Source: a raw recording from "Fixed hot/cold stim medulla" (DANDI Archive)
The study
The authors image the hindbrain of live larval zebrafish by two-photon microscopy while the water flowing past is warmed and cooled, to ask how medulla neurons represent hot and cold. Optical planes are recorded one after another, each during its own run of the same temperature sequence.

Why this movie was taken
It is one plane (index 2) of fish 89, 7 days old, nac -/-; Elavl3-H2B:GCaMP6s, aimed at the medulla; neighbouring regions may be included. It was not chosen for what it shows. One grey panel: each small spot is a neuronal nucleus, brighter when its neuron is active. 171 frames, each a 6.3 s average (brief events are blurred), 0-1068 s; pixel 0.893 µm. Contrast is fixed, gamma 0.75, lightly smoothed; no motion or bleaching correction. Speckle is photon noise; focus can drift. Approximate water temperature (°C): 24.7 at 0 s; 18.1 at 75; 25.4 at 101; 23.7 at 133; 31.3 at 159; 28.4 at 192; 34.5 at 222; about 32.4 at 250-316; cooling to 17.8 by 408, held to 495; 25.2 at 538-624; 33.1 at 664; 32.0 at 742; 25.2 at 804; 18.0 at 917, held to 969; 29.6 at 1004; 25.0 at 1049; 31.4 at 1068.

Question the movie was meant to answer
Does the brightness of any nuclei change with water temperature, and if so which, where and when?

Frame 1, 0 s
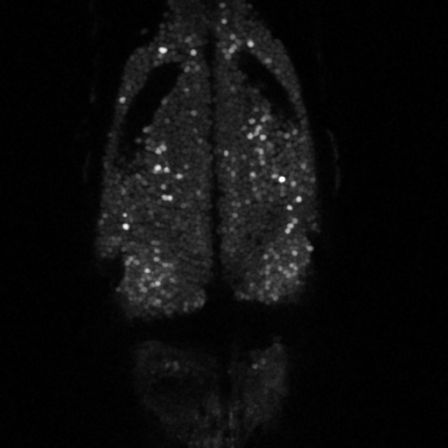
The hindbrain of a 7-day-old zebrafish is seen here in one optical plane, its two halves separated by the dark midline. The medulla probably tapers toward the spinal cord at the narrow end. The dense nuclei at the broad end are probably rostral hindbrain or cerebellum, with dimmer midbrain tissue beyond the gap. GCaMP6s sits in neuronal nuclei, so dark lateral areas free of nuclei are probably neuropil, where axons and dendrites meet. When a neuron fires, calcium enters and spreads to the nucleus, and the reporter brightens and then fades over seconds.

In other work, trigeminal and other somatosensory neurons carry temperature signals from the skin into the hindbrain, where circuits turn them into swimming and turning. Warming and cooling the water will test whether medullary neurons follow heat, cold, or the rate of change.

At 24.7 °C, before the first cooling, most neurons are dim and probably quiet. A sparse minority is bright: scattered lateral cells on both sides, a few near the caudal end, and paired rostrolateral clusters. This rough bilateral symmetry suggests matching cell groups in each half. One frame cannot separate ongoing firing from strong reporter expression or a response to scan onset, so none can yet be called temperature-responsive.

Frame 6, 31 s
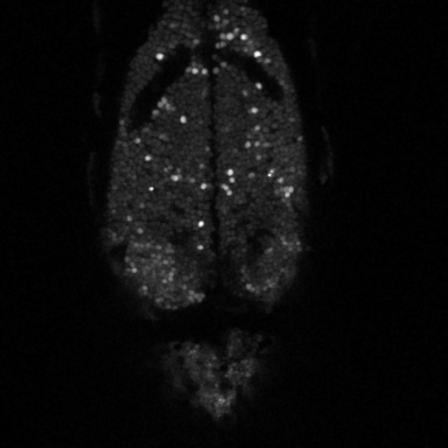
Different hindbrain cells now lie in the optical plane, so most of the early change is not neuronal activity. Up to about 13-19 s, the outline, neuropil spaces and tissue beyond the rostral gap all change shape together, as expected when the brain settles in depth. That shifting tissue could be midbrain or hypothalamus, so my earlier midbrain label is uncertain.

From 19 to 31 s the anatomy is steadier while the water cools. A few separate nuclei brighten step by step: paramedian cells on both sides in mid-hindbrain, one beside the midline further rostrally, and a single cell near the neuropil. Their dim neighbours do not follow, and one bright lateral nucleus fades. The rising cells may be early cooling-driven neurons, with calcium building up in the nucleus, but residual drift of a few micrometres could also bring bright nuclei into focus. Return of the signal during later cooling would be the test. Two intense specks smaller than nuclei are probably debris or condensed nuclei.

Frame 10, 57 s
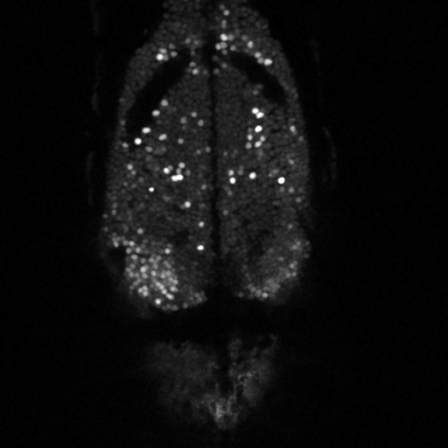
As the water cools toward about 19-20 °C, a dense group of neurons at the rostral end is recruited on one side only. Its nuclei brighten cell by cell from 38 to 57 s, while the matching region across the midline gains only a few brighter cells along its edge. The tight packing fits cerebellar granule cells, which in other work respond to both sensory input and swimming, so this could be cold-driven or linked to movement. The asymmetry may be real, or a tilted brain may expose different layers on each side.

Another depth shift, between 31 and 38 s, again reshapes the tissue beyond the gap, so cells that appear then are ambiguous. Afterward the anatomy holds steadier, and the granule-like cells keep rising, which favours calcium entry. In the medulla, a lateral column on one side and cells bordering the neuropil on the other stay bright, as expected of sustained cold drive. Several cells flanking the midline that were bright at 31 s have faded, weakening their case as cold-following neurons.

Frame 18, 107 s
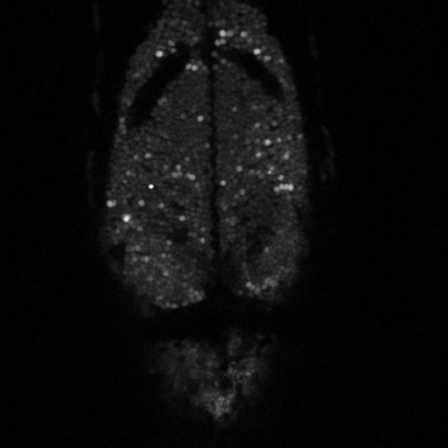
Cooling recruits neurons across the hindbrain, and rewarming silences most of them. Activity peaks around the coldest point: by 75-82 s the medullary columns and mid-hindbrain clusters are strong on both sides, and new paramedian neurons line the rostral midline in both halves. As the water warms from 18 to 25 °C, many are fading by 88 s and dim by 101-107 s, roughly as expected once firing stops and nuclear calcium clears. They could encode cold itself or cooling; a long cold hold would separate these.

The granule-like group brightens on the second side too, though less, so my earlier one-sided recruitment was partly a difference in strength or timing.

Tissue beyond the gap shifts in depth at 75-88 s, leaving the newly appearing cells less certain. It looks similar at 57 and 101 s, so the broad loss between those times is probably neuronal. A rostrolateral neuron and a few lateral cells opposite stand out at 101-107 s, possible warming or cold-offset responses. Some caudal neurons stay bright, suggesting activity not strictly tied to cold.

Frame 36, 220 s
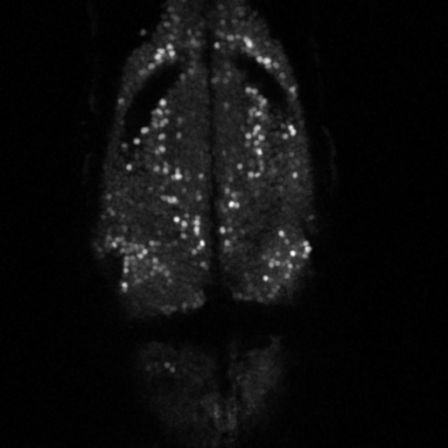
Heating recruits a small paramedian group in the rostral hindbrain. Its cells are dim at 144-151 s, near 27-29 °C, begin to rise at 157 s and are bright at 163 s, just after the 31 °C peak, with a pair opposite. The optical plane looks similar at 144 and 163 s, so calcium entry is the likelier cause. The same group brightens at 157-163 s in a separate run of this fish, but with smeared nuclei there, so movement evoked by heating is as plausible as heat drive itself.

At 176 s, while the water cools slowly near 30 °C, a brief burst triples the number of bright medullary neurons on both sides for a single frame. The depth is steady, so this is neuronal, and temperature is hardly changing, which suggests a swim or an arousal event. The paramedian group dims by 188 s and is partly back by 201 s as heating resumes.

Near 34 °C, at 220 s, far more neurons are bright: columns beside the neuropil, paramedian cells and rostrolateral clusters in both halves. However, the depth has shifted sharply, exposing different cells, so their recruitment cannot be timed here. The columns I linked to cold at 75-82 s also appeared around a depth shift, so their cold preference is unproven. The row of lateral cells bright at 107 s mostly fades by 144 s, suggesting a transient response.

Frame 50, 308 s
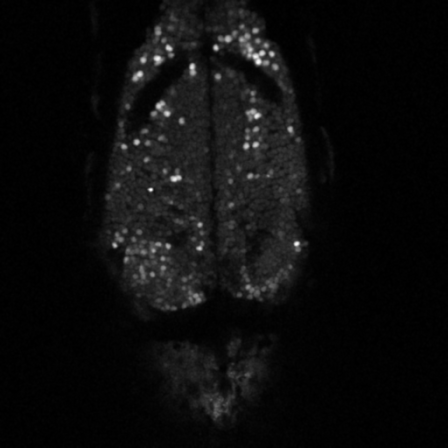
Under nearly steady warmth (about 32.4 °C from 250 s), the medulla keeps a core of bright neurons. Cells bordering the neuropil in both halves, and a tight mid-hindbrain cluster, persist from 232 to 308 s, so they are probably tonically active or strongly labelled. Similar columns were bright near 18 °C, which further weakens my earlier cold label. The columns thin after the 34.5 °C peak, possibly through adaptation, but depth drifts over the same period.

At 295 s, many more neurons brighten weakly on both sides of the medulla and along the rostral midline, and most are dim again by 308 s. Persistent nuclei remain recognisable, so a brief burst is likely, perhaps accompanying swimming, though a small depth change may contribute. Temperature alone does not explain it.

By 308 s, a patch of neurons in one granule-like half is bright in warm water, but it flickers between 250 and 308 s as the depth changes, and the neighbours that led the response to the first cooling stay near baseline. The two sets are therefore different cells, and the cold preference of the first is not contradicted. A caudal paramedian pair and the denser caudolateral clusters emerge gradually, through slow recruitment or drift.

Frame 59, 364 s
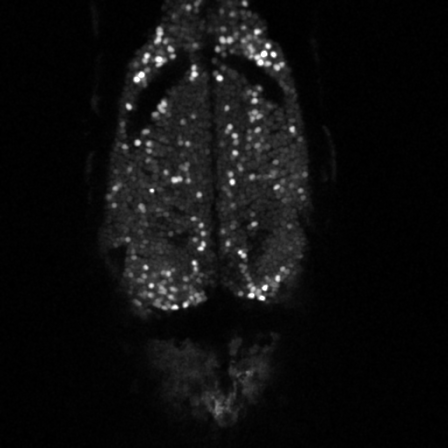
Cooling from about 32 toward 25 °C recruits a new set of neurons while the water is still warm. From 346 to 364 s, a string of paramedian medullary neurons brightens cell by cell on one side, with only a few weaker counterparts opposite. Rostral paramedian cells and granule-like cells along the rostral edge rise in both halves. The tissue beyond the gap looks much the same, so calcium entry is likelier than a depth change. At 101-107 s, near 25 °C but during warming, activity was fading, so these cells may report falling temperature rather than absolute cold; the coming cold hold can test this.

The granule-like cells bright at 308 s were mostly dim by 327 s, and the later group lies closer to the rostral edge, suggesting separate subsets. A broader, brief burst at 333-339 s probably accompanies movement: many nuclei are smeared at 333 s, soon after cooling begins. The rostral paramedian cells that I linked to heating at 163 s join this burst while the water cools through 30 °C, so movement or arousal could drive them too. One neuropil-bordering column faded by 327 s and then returned with the burst, so it is not simply tonic or strongly labelled, as I suggested.

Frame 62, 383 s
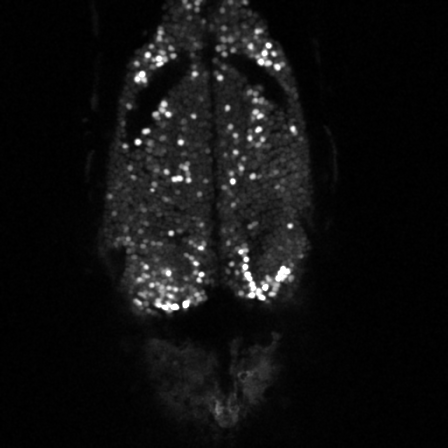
As the water cools from about 25 to 22 °C, granule-like neurons at the rostral edge are recruited more strongly in both halves. On one side, a chain of cells bordering a dim region brightens step by step from 364 to 383 s, spreading into a continuous bright strand, while its lateral cluster rises sharply near the end. Opposite, the edge cells intensify more modestly. This graded build-up fits cooling-driven firing with calcium accumulating in the nucleus. However, the chain is not the population recruited in the first cooling: at the same depth, with colder water near 18-19 °C, its cells stayed near baseline at 69-75 s, when the dense lateral group of the other half was bright. A drop that begins in warm water, or lasts longer, may be what engages the chain.

The paramedian string that rose by 364 s is already losing its more caudal members, although cooling continues, while a few cells nearer the rostral edge brighten. The faded cells are therefore not simple cold or sustained cooling-rate reporters, as I suggested; they may adapt, or prefer intermediate temperatures. Neuropil-bordering columns strengthen in both halves, while several lateral medullary cells fade.

Tissue beyond the gap changes texture slightly by 383 s, so slow depth drift may contribute, especially to isolated cells appearing or fading.

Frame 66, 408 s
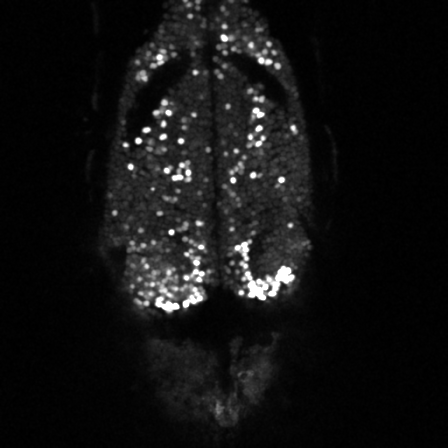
Falling temperature, from about 22 to 18 °C, recruits more of the granule-like population in both halves. On the stronger side, cells at the chain's caudal end join by about 396 s, and the rostral-edge and lateral clusters then fill in until neighbouring nuclei merge. Opposite, the medial edge builds more gradually. This growing recruitment fits sensory drive that strengthens with cold, although slow nuclear calcium accumulation would also smooth the rise.

In the medulla, one lateral neuron on each side brightens from 390 to 408 s, at roughly matching positions, and further cells join the neuropil-bordering columns. These are good candidate cold-responsive cells. In contrast, the caudolateral clusters and a caudal paramedian cell fade, so cooling does not excite all neurons; they may be heat-preferring or inhibited by cold.

The tissue beyond the gap changes only slightly, so drift is a poor explanation for the broad rise. The cold hold now beginning can separate cold itself from cooling.

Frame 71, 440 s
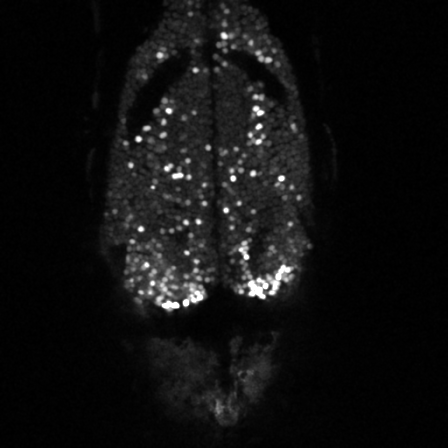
Holding the water near 18 °C separates a sustained cold response from a transient one. The chain bordering the dim region and the opposite medial edge stay strong until about 421 s, then lose brightness cell by cell, and the merged lateral cluster thins by 440 s. A core along the rostral edge stays bright in both halves. The fading cells probably report falling temperature or adapt to cold, while the core is a better candidate for encoding cold itself, though its saturated signal could hide a partial decline.

The neuropil-bordering column persists on one side but weakens opposite, and the caudolateral clusters keep fading. New paramedian neurons rise from about 421 s, including one that stays bright beside the midline, and two lateral cells join by 433 s. With the temperature steady, these may be delayed cold responders or linked to a changing behavioural state.

The tissue beyond the gap looks nearly unchanged, which argues against a large depth shift, but a small drift could affect individual cells.

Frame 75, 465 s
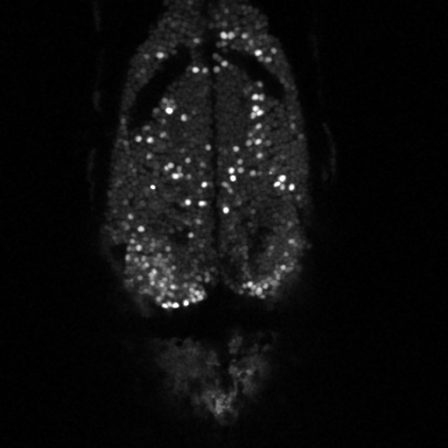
With the water still near 18 °C, the granule-like neurons on the chain-bearing side lose their drive while parts of the medulla stay active. Their chain fades progressively from 440 s and is nearly lost by 459-465 s, about three-quarters of its brightness gone, and the merged rostral-edge cluster dims until single nuclei separate. This decay under constant cold fits adaptation or a response to cooling that outlasts the temperature change. The core I called a candidate for encoding cold itself holds up better on the opposite side, but edge cells there also lose about a third, so adaptation is a matter of degree.

In the medulla, the neuropil-bordering column persists on the chain-bearing side, as does the bright cell beside the midline. Two paramedian neurons opposite rise from about 446 s and stay bright, and a lateral group gains members by 465 s, so they may be delayed cold responders or state-linked cells. Another paramedian neuron peaks near 446-452 s and fades.

The tissue beyond the gap changes slowly throughout, so the depth drifts a little, but the unequal loss in the two halves and the neurons rising in place favour real changes in firing.

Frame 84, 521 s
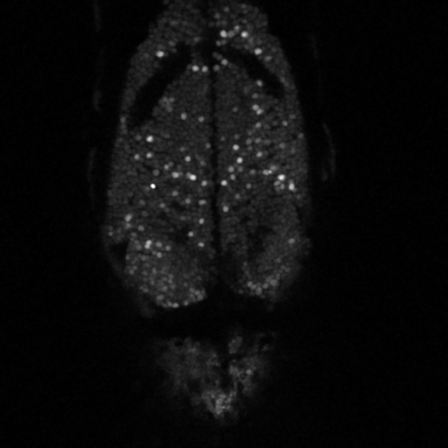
Rewarming withdraws the drive from neurons that had stayed active through the cold hold. In the granule-like half opposite the chain, many cells remain bright to 503 s, then fall together by 515-521 s as the water passes roughly 21-22 °C. The bright cell beside the midline, the two paramedian neurons opposite and the neuropil-bordering column on the chain side follow the same course. Sustained activity in cold and loss on warming, as in the first rewarming, strengthens the case that these cells report cold. The column was also bright in warm water, so it may respond to both extremes or to behavioural state.

A few cells differ. One paramedian neuron strengthens by 503-515 s, and a neighbour across the midline and a small rostrolateral group stand out at 521 s, possibly warming or cold-offset responses.

Tissue beyond the gap shifts slightly near 484 and 515 s, so the neuron that brightens abruptly at 484 s is ambiguous, but most fading nuclei remain recognisable in place, favouring calcium clearance.

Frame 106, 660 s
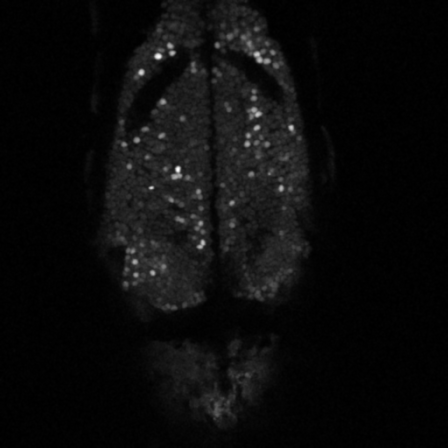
Reheating from about 25 to 32 °C recruits a distinct set of neurons, and the medulla fires a brief burst as the water reaches 32 °C. Rostral paramedian cells are dim at 635-641 s, rise from 647 s near 31 °C, and peak at 653 s, when many medullary neurons on both sides brighten for about one frame; by 660 s the burst has largely gone, and the paramedian cells have dropped by about two-fifths but remain visible, with a few weaker partners opposite. The group was also seen near 31 °C at 163 s, so its return supports a link to heating, but it has brightened in other bursts too, so heat may act by evoking movement or arousal. Caudolateral clusters gain bright members on both sides, supporting my earlier guess that they prefer heat. The granule-like edge stays weak, but a few rostrolateral cells in one half light up, so heat reaches a different subset.

The neuropil-bordering column opposite and a tight mid-hindbrain cluster were already visible by 616-635 s, then intensify, so heat probably adds to ongoing activity. Some caudal cells near the midline fade instead.

Depth shifts by 547 s and largely returns by 616-635 s, making activity during the 25 °C hold hard to compare. However, many medullary cells bright at 521 s are dim at 635 s in a similar plane, consistent with waning cold drive. From 647 to 660 s the depth is steady, so the burst is neuronal.

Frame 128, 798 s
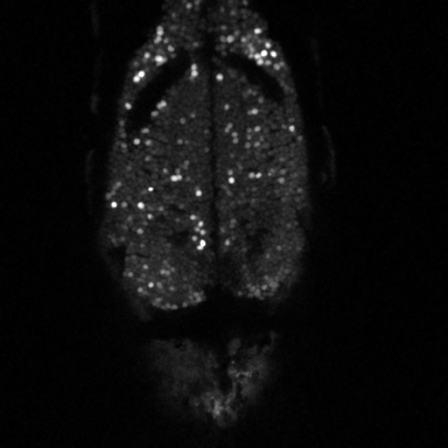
Cooling from about 32 toward 26 °C recruits medullary neurons while the water is still warm, as in the first cooling from steady warmth. One paramedian neuron switches on between 773 and 792 s, and two lateral cells in the opposite half rise sharply between 773 and 798 s. A second cell close to the midline only fluctuates. Scattered granule-like cells strengthen modestly. These cells may report falling temperature, although movement-linked drive is possible. The chain along the granule-like edge, which lit up strongly in the earlier cooling through the same temperatures, stays near baseline.

The caudolateral clusters stay strong or brighten further during this cooling, so heat alone does not explain them; prolonged warmth or behavioural state may matter. The rostral paramedian group also persists and intensifies by 798 s, so my earlier heating-response label was too narrow. The neuropil-bordering column in the opposite half is thinner than at 660 s, probably from adaptation or waning heat drive.

The plane holds until about 672 s, just past the 33 °C peak, then shifts one way by 679-704 s and the other way at 716-729 s, so activity between those times cannot be followed. By 754 s the plane again resembles 660 s and then stays steady, making the later rises likely calcium signals.

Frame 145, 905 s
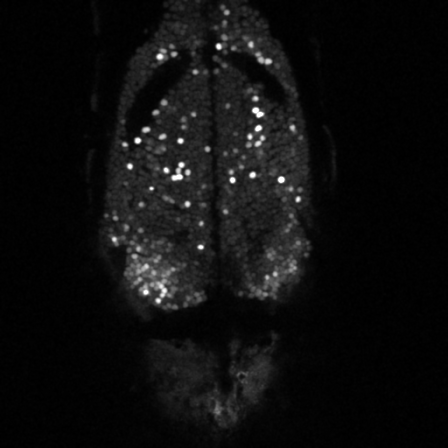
Renewed cooling from about 25 to 19 °C replaces the neurons active in warmth with a cold-recruited set, after a lull while the water rests near 25 °C (804-862 s). Caudolateral clusters thin steadily from about 817 s, and the rostral paramedian group shrinks to isolated cells, repeating their loss in the earlier cooling and supporting warm preference or inhibition by cold. The neurons that rose by 798 s part ways. One lateral cell fades by 829 s, soon after cooling pauses, as does the fluctuating cell near the midline; the other lateral cell stays bright until about 886 s; and the paramedian neuron remains bright through 905 s. They are not one class: the first could follow falling temperature, while the last holds its firing across the plateau and into the cold.

Granule-like cells in one half start to rise at 867-880 s, near 24-23 °C, within seconds of cooling resuming, followed by the other half at 886-905 s. Between 886 and 905 s, a neuropil-bordering medullary column and a mid-hindbrain cluster across the midline intensify sharply. The lull on the plateau and the prompt rise afterwards favour drive by cooling itself, growing as the water gets colder, over a fixed cold threshold.

Tissue beyond the gap changes texture at 886-905 s, so drift probably sharpens the last step, but many rising nuclei were already visible as dimmer cells.

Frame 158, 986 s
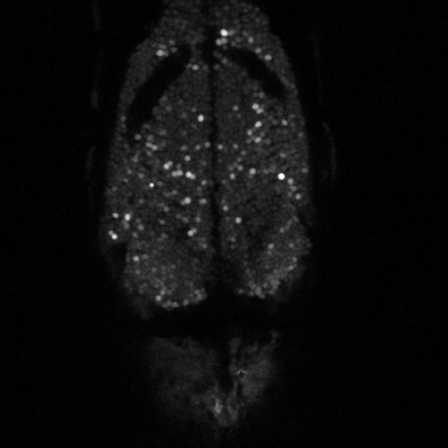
The second cold hold recruits hindbrain neurons in two waves, and rewarming then silences most of both. Granule-like cells, the neuropil-bordering columns and the mid-hindbrain cluster peak at about 917-930 s, as the water reaches 18 °C. The dense lateral group of one half leads, as in the first cooling, whereas the chain that dominated the cooling from 32 °C stays near baseline at a matching depth. This cooling, like the first, began near 24-25 °C, so thermal history probably selects which cells respond. The active cells weaken in both halves by 961 s, before warming starts, which fits adaptation or a response weighted toward cooling. My earlier case for sustained cold coding in one granule-like half is therefore weaker.

Several paramedian neurons on both sides of the midline instead rise mainly between 930 and 961 s and stay bright to 974 s. A similar delay followed the start of the first hold, so slow integration of cold or a changing behavioural state is plausible. By 986 s, near 22 °C, most of these cells and most granule-like cells have dimmed, as expected when firing stops and calcium clears. A few rostrolateral neurons in one half stand out, recalling the rewarming at 521 s.

A slow depth change from about 942 to 961 s could exaggerate the handover between waves.

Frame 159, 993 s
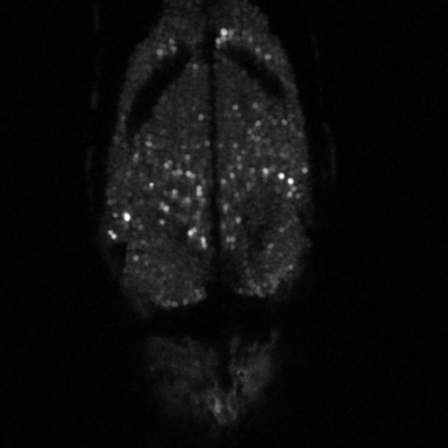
Fast rewarming, from about 22 to 25 °C, switches the hindbrain from its remaining cold-period activity to a new set of neurons within one frame. Several rostral paramedian neurons brighten beside the midline in one half, with a weaker pair opposite, resembling the groups seen near 31 °C at 163 s and 653-660 s. Warming may therefore drive them, but the group has also joined bursts in steady warmth and early cooling (295 and 333 s) and stayed bright during cooling at 798 s. A link to movement or arousal, which warming can trigger, fits these occasions at least as well as temperature sensing.

Two lateral neurons in the opposite half also rise sharply next to one that was already bright, while a rostrolateral cell on the first side intensifies. Meanwhile, more caudal medullary neurons and the granule-like edge keep dimming, as expected from calcium clearance.

The tissue beyond the gap is nearly unchanged, and many nuclei stay in place, favouring neuronal activity. Some new cells look stretched, however, so the fish has probably begun to move within this frame.

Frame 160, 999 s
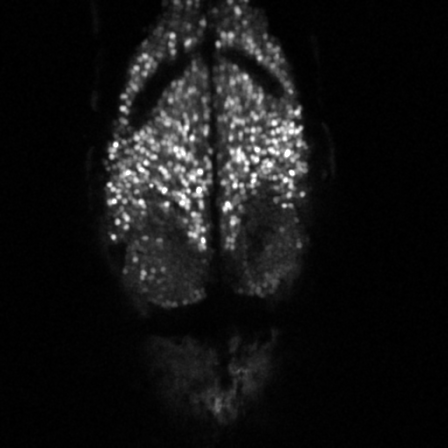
Rapid rewarming through about 28 °C triggers a near-global burst of firing in the medulla. Within one 6 s frame, at least 160 previously dim neurons brighten in both halves, from beside the neuropil and midline to the lateral strips and caudal end, so that more than half of the distinguishable medullary nuclei are active. The outline, neuropil spaces and tissue beyond the gap barely change, so a depth shift cannot explain most of this; calcium has entered many nuclei at once.

The granule-like regions mostly stay dim, apart from a scattered group in one half, so this is a regional recruitment, not a general brightness change. Earlier passes through similar temperatures recruited far fewer cells, so temperature alone is an insufficient cause. Yet the timing is not chance: a broad medullary burst appears at 993-999 s in three separate runs of this fish at other depths, though not in two other fish. The large, fast rise from 18 °C therefore probably provokes vigorous swimming or struggling in this individual, or a strong arousal state; stretched nuclei fit movement. A seizure-like discharge is less likely but not excluded. The cells I linked to warming at 993 s may instead have been the leading edge of this event.

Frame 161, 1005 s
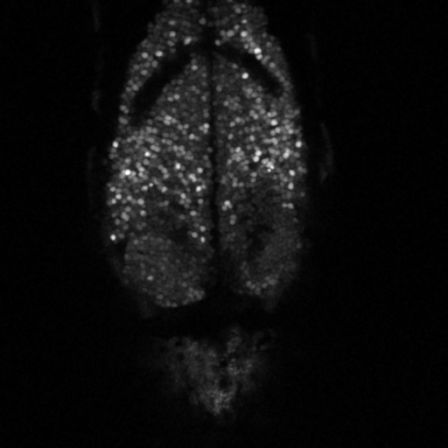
The medulla-wide burst is collapsing just as the water reaches its peak near 29.6 °C, so most of these neurons do not simply report warmth. About two-thirds of the neurons that lit up have dimmed within one frame, in both halves, as expected if a brief, synchronous volley has ended and nuclear calcium is clearing. The stretched nuclei of 999 s are now mostly round, which supports swimming or struggling during the burst.

The loss is uneven. The rostral paramedian columns and the scattered granule-like group shrink to a few cells, while many lateral medullary neurons in both halves and a small pair beside the midline remain moderately bright. These may still be firing, or may simply have loaded more calcium. A few isolated caudal and lateral cells now stand out.

However, tissue beyond the gap has changed shape, so the brain has shifted in depth, probably after the movement. Part of the fading, and some newly distinct cells, may reflect different neurons in focus.

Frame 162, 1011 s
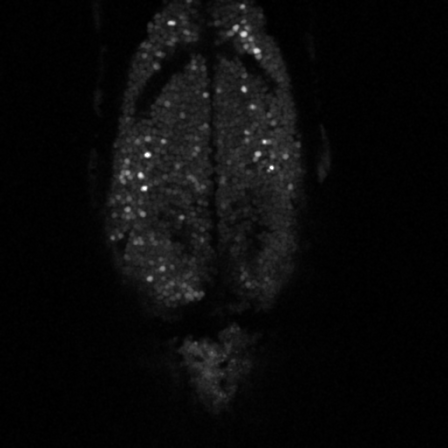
The medulla-wide volley is over, leaving a sparse set of active neurons while the water is still near 29 °C. The count of bright medullary neurons has fallen about tenfold within 12 s of the burst, back to the level before it. This further separates the volley from warmth itself and fits calcium clearing after brief firing, probably tied to movement or arousal. Most of the lateral neurons I thought might still be firing have also dimmed, so residual calcium is the better explanation.

A small cluster beside the neuropil and a lateral cell opposite stay bright in place, suggesting continued firing. The caudal strip in one half gains several bright members, and a few lateral cells and granule-like neurons on the other side strengthen, possibly as delayed or warmth-related activity.

The tissue beyond the gap has changed shape again, so different depths are being sampled. The very steep loss, and the newly bright cells, may partly reflect that shift.

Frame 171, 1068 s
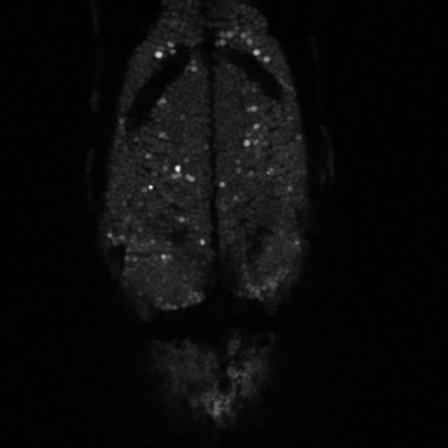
As the water cools from about 29 to 25 °C, most lateral medullary neurons left bright after the volley go quiet, and a few cells take over. By 1018 s, a neuron near the midline and one in the opposite half brighten; the first fades by 1043-1049 s, the second only weakens from 1049 s. Two or three cells near the caudal neuropil instead rise gradually to 1049 s, as if calcium were accumulating with falling temperature. Caudal clusters and one granule-like edge stay moderately active. The plane is fairly steady from 1018 to 1043 s, so these are probably real calcium signals.

Reheating to about 31 °C evokes no comparable medulla-wide burst at 1055 or 1068 s, despite a similar rate of warming, which further separates the 999 s volley from temperature and its speed of rise. It may have depended on the cold start or arousal. The tissue beyond the gap and the neuropil change shape at 1055-1068 s, so newly bright mid-hindbrain cells cannot be called heat-responsive; the rostral paramedian group does not clearly return.

